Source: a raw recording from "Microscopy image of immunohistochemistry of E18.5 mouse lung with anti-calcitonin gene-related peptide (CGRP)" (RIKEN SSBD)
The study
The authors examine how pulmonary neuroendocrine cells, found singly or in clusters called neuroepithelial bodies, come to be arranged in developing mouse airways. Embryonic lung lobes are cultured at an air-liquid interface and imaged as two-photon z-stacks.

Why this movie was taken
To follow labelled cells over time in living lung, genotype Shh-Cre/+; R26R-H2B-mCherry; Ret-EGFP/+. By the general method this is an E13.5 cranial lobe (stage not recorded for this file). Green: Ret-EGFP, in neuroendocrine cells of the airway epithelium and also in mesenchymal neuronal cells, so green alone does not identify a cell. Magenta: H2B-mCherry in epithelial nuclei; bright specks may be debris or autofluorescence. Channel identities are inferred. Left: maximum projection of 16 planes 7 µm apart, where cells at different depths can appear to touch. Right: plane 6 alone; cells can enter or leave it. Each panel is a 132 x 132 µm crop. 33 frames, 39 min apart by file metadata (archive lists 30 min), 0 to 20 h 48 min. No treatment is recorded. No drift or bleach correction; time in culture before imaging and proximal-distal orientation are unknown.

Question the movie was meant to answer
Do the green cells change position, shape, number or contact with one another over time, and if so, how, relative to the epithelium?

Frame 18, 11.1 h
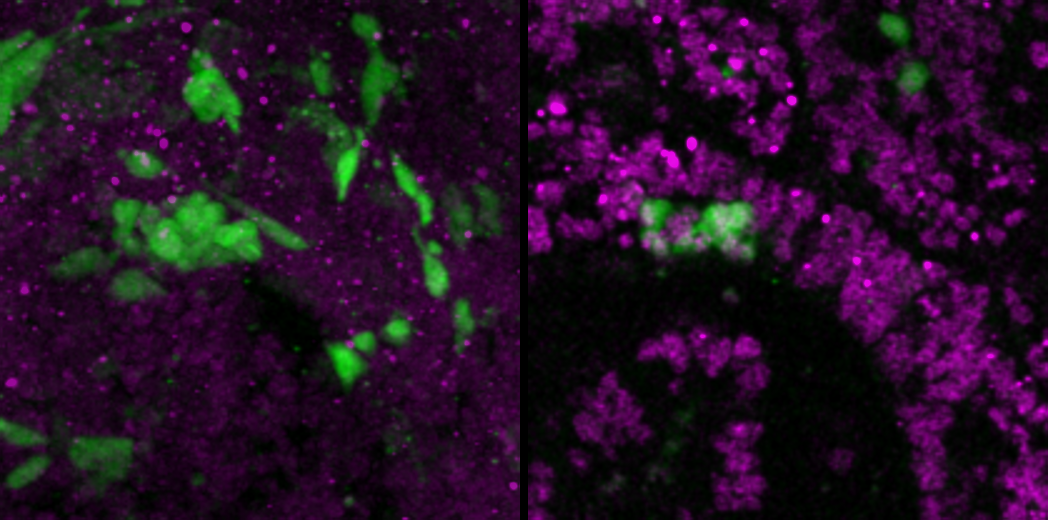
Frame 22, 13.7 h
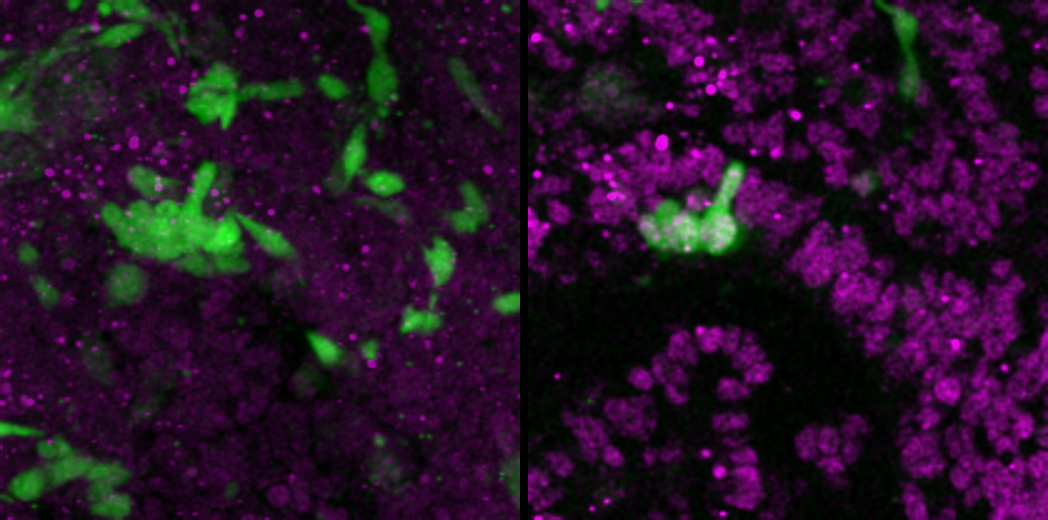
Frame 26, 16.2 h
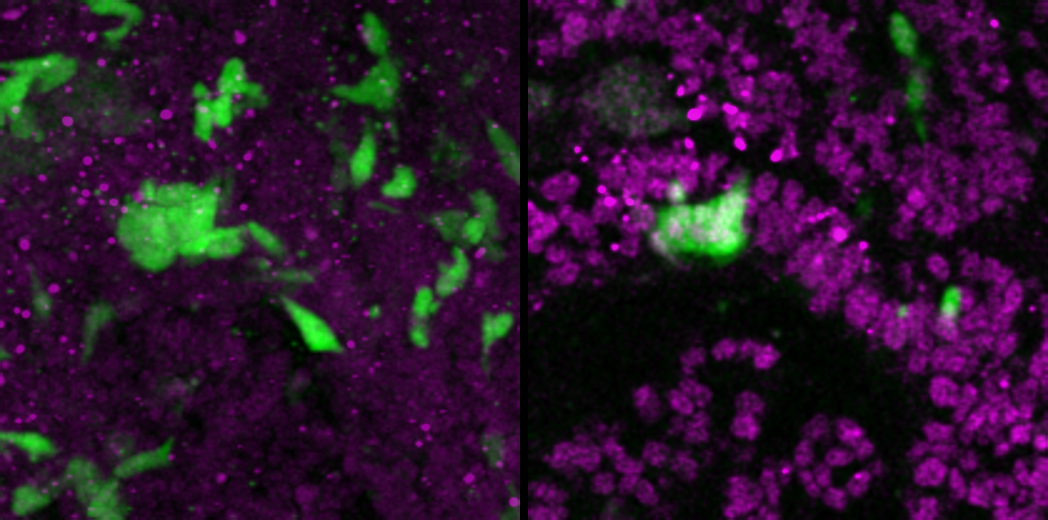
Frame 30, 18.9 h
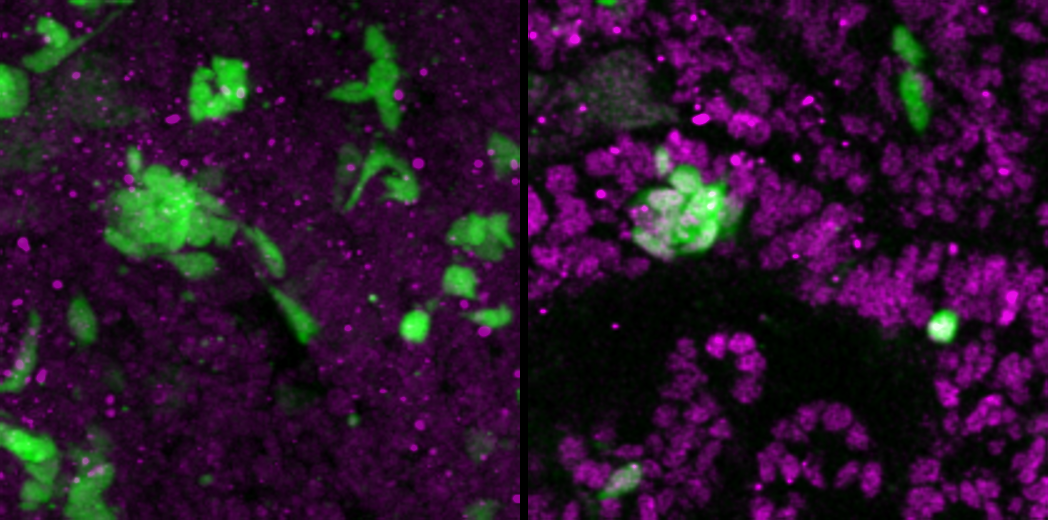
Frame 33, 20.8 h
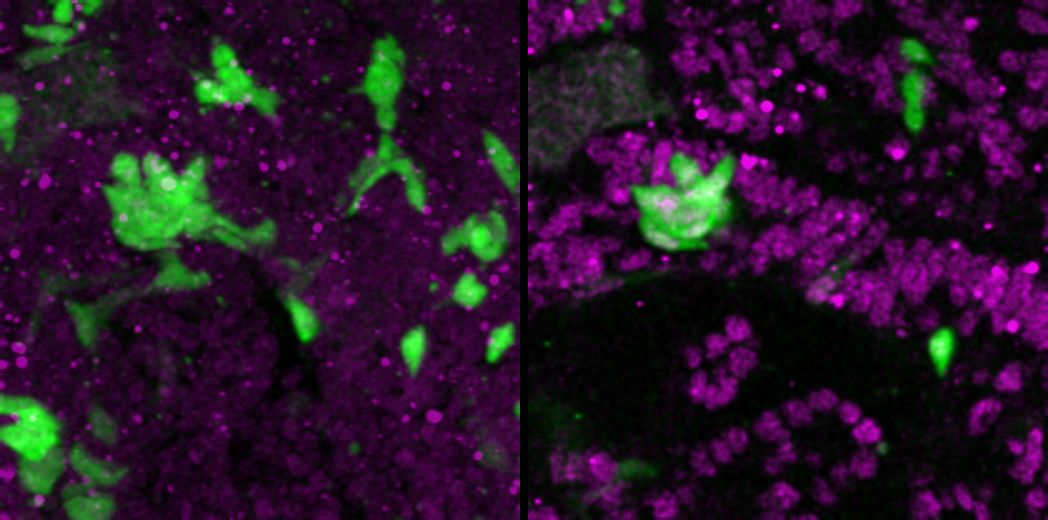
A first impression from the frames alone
Cells extend across the epithelium only after they have gathered: a tangential phase, then a radial phase. Seen: until about 6.5 h the bend cells lie flat along the border. They thicken from 7.2 h, and long extensions across the epithelium appear in this group only from 11.7-12.3 h, first one and later several above a shared base at 20.8 h. Known: neuroendocrine cells gather by migrating, and mature neuroepithelial bodies are columnar with access to the lumen. Inference: contact between members may switch their axis from along the basal surface to apical-basal, so lumen access could be regained after assembly, one cell at a time. Depth drift could hide earlier extensions outside plane 6.

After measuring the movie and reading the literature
Gathered airway sensory cells stand up late
In one cultured embryonic mouse lung, some neuroendocrine cells of a cluster that had lain flat along the base of the airway lining later stood upright within it, but lone cells in the same tissue were upright without gathering, and a shifting optical slice may explain part of the timing.

The decisive tests, reslicing the full stacks along the airway wall, repeating in other clusters, and marking apical junctions, cannot be run here. What follows concerns one cluster in one movie, mostly one optical plane.

Neuroendocrine cells of the developing airway travel along the base of the epithelium and gather at branch points (authors' review, PMC7774893). The first reader proposed that members lie flat while gathering and cross the epithelium only afterwards, perhaps because contact switches their axis.

The word 'only' fails. Two of two lone green cells followed in the same epithelium are radial without any cluster, at 0-2 h and at about 15.6-17.6 h; green then shifts toward the basal side in both. In the projection a dim upright cell stands above the cluster from 8.5 h, three hours before the claimed start. Flat nuclei remain at the cluster base to the end, so not all members change. The review lists apical extensions among features of migrating cells.

The overall shape change is nevertheless there in plane 6. Cluster height is about 5-9 um in all but one frame to 6.5 h, 12-14 um from 7.2 to 11.7 h, and 17-26 um from 12.3 h on, with a final length along the border of 22-29 um. Five thresholds agree, two of them relative to brightness.

Three upright sites were examined for H2B. Two contain a nucleus-bearing body. At one of the three, the body is on the luminal side at 13 h and the nucleus lies basally by 14.3-15 h under an H2B-poor process. The second shows a rising H2B body that leaves the plane; the third is intermediate. Whether each site is one cell throughout is inferred. A tip comes within about 1-4 um of the inner nuclear limit in frames 20-27, with unstable values later; lumen contact is untested.

Single-plane excerpting could have produced much of the timing. A lumen-like patch enters plane 6 at frame 20, as upright cells appear, so the section probably moved from grazing to crossing the epithelium. The projection shows mostly flat members early, which argues against geometry alone, but it cannot show axes along depth, and its late rounding is not clean: frames 31 and 33 are elongated again.

The best reading is ordinary: migrating cells regain upright shape as a cluster packs, with crowding and section geometry contributing. Kuo and Krasnow could not be opened; from memory they report epithelial structure re-established at cluster sites. The source paper was not readable. A contact-triggered switch is not supported; the nucleus-first order rests on one site.

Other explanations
1. Section geometry: plane 6 grazes the epithelium early and cuts it through the lumen later, so upright cells become visible late. For: lumen-like patch from frame 20; plane-6 share of projected cluster area 0.26-0.73 to frame 19, 0.54-0.88 after. Against: in the projection, members are also mostly flat bands early, and the group becomes rounder late in most frames. Axes along depth cannot be seen. About 25% as main cause.
2. Crowding: more cells over a small base are forced into columns. For: plane-6 area grows from 46 to about 450 um2 while tangential span stays about 22-30 um in most frames. Against: flat cells persist at the base. About 15%; overlaps with the best explanation.
3. Contact between members switches their axis. For: order in this cluster. Against: 2 of 2 lone cells radial; hours of apparent contact first. About 5%.
4. Interkinetic nuclear movement or division: could explain a nuclear body apical at frame 21 and basal at 23-24. No clear mitotic figure identified; narrow rod-like H2B profile inside the cluster at frame 28 could be one, so division within the cluster is not excluded.
5. New arrivals entering from neighbouring depths, including lone radial cells joining the group. For: separate H2B body at left, frames 26-30. Not excluded without the stack.
6. Brightening alone: rejected by relative thresholds.

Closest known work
Nearest opened: PMC7774893, Noguchi, Furukawa and Morimoto 2020. Same: basal migration, then clustering. Against the claim: apical extensions are listed among features of MIGRATING cells. Left as new: only the timing of upright shapes in one cluster and nucleus-containing bodies at 2 of 3 upright sites.
PMC4597318, Kuo and Krasnow 2015 ('slithering'): tried, not in the open collection. From memory, a lead only: cells transiently lose epithelial character and re-establish epithelial structure at cluster sites. If so, the general order is already known.
PMC11152561: opened in part; specification, migration, cluster formation; no axis data in passages read.
PMC9984344: opened in part; SOX2/SOX21 and clustering; no axis data in passages read.
PMC9721618, PMC11340541: opened in part; nothing on this point in passages read.

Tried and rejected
Whole-cluster principal-axis angle: unstable in a nearly round cluster (1-48 degrees late). Epithelial thickness beside the cluster: fails in many frames (zeros and values above 40 um). Projection bounding boxes: neighbours at other depths merge in and out, and frames 31 and 33 are again elongated (major/minor 1.96 and 1.76), against a clean rounding. Nucleus-free area as lumen measure: not specific. Dim upright cell before frame 14: orientation inconsistent, no claim. Protrusion mask before frame 20: picks cluster lobes, mostly not upright. The earlier wording that members insert one at a time is withdrawn: it was not shown. Tests that cannot be run here: reslicing the stacks, replicates, apical-junction marker. Searches on re-insertion, polarity and Slit-Robo found no nearer paper.

